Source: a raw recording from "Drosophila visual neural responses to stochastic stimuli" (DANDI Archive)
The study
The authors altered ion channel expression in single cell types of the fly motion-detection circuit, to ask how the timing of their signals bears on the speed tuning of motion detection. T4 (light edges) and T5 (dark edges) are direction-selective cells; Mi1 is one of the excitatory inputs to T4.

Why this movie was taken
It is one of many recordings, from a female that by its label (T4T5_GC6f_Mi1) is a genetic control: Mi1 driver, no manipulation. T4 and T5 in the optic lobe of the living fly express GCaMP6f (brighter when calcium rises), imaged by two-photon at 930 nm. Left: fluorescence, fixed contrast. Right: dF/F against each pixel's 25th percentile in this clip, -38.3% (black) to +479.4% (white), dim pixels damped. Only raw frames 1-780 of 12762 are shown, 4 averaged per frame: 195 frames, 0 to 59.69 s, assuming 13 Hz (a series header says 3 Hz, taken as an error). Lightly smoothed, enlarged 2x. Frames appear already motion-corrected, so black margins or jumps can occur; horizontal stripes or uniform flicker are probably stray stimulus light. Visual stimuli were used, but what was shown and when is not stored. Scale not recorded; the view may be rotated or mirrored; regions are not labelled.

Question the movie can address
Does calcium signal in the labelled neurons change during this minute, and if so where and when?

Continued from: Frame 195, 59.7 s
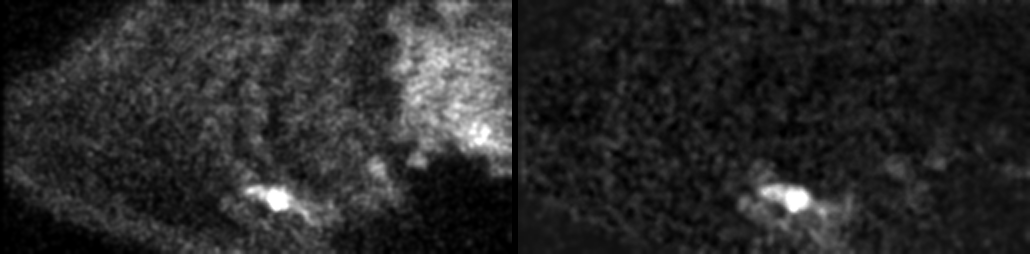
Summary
T4 and T5 neurons compare differently timed inputs from neighbouring points of the eye and carry direction-selective signals to the lobula plate, where each layer is known to collect one preferred direction. Here GCaMP6f reports calcium in curved neuropil bands, probably their terminals, in fine straight neurites beyond them, probably axons, and in strips along the tissue borders, probably dendritic layers.

The terminals rest at first; a brief change at 0.9 to 5.8 s is tissue displacement. Weak lower signal at 8.6 s leads to upper patches; activity switches to the lower end at 11.1 s and climbs one band until 12.9 s, with a second band joining at 12.6 s. Calcium is back near rest by 15.1 s. A second burst begins at about 33 s, runs down the neighbouring band until 35.4 s, and reappears in upper terminals from 36.6 to 38.2 s. A third begins at 57.5 s and has moved to lower terminals by 59.7 s. Weak runs, about a tenth as large, retrace the first climb at 23.4 s and the descent at 45.8 s. Brief, staggered responses fit a moving stimulus crossing small, retinotopically mapped receptive fields.

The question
Yes: calcium changes strongly, locally and repeatedly, in bursts at about 8.6 to 14.5 s, 33 to 38 s, and from 57.5 s to the end, with faint runs at about 23.4 and 45.8 s. It rises in patches of the bands, in the straight neurites and along the lower border; the bright mass, probably T4/T5 cell bodies, which lie in the lobula plate cortex (PMC6797552), changes by no more than about 10 to 15%, as it also does during the early displacement. The clearest evidence is the compact cluster at 12.3 s, the curved bar at 34.8 s and the lower patch at 59.7 s, against the flat map at 0.0 s. The movie answers when and where within the image clearly, but only partly where anatomically: the layers, T4 versus T5 and the stimulus are unknown.

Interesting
1. Activity climbs one band in the first burst and descends the adjacent band in the second, with little overlap. Neighbouring lobula plate layers 1 and 2, or 3 and 4, prefer opposite directions (PMC5997761), so a reversed stimulus is the likeliest cause, though not shown. Aligning responses to known stimulus directions, with layer markers or subtype-specific drivers, would test it.

2. Strong bursts come about 24.5 s apart, and the third repeats the first about 48 to 49 s later. Two other control flies of the same genotype are also active at about 10 to 14 s, 32 to 36 s and near 59 s, and in one of them travel reverses between the first two; this strongly favours a timed visual stimulus over an internal rhythm. A further control and a manipulated fly follow other time courses, so stimuli may have differed. The remaining frames, or a recording in darkness, would test it.

3. The lower border rises up to about fourfold in place, and its signal travels along it, during the first two bursts, which displacement cannot explain. The upper border instead brightens modestly around the two weak runs. They may be the T4 and T5 dendritic layers, driven by edges of opposite sign, but this is a guess: the upper signal is small and partly lingers, as slow movement would. Separate T4 and T5 drivers, with bright and dark edges, would test it.

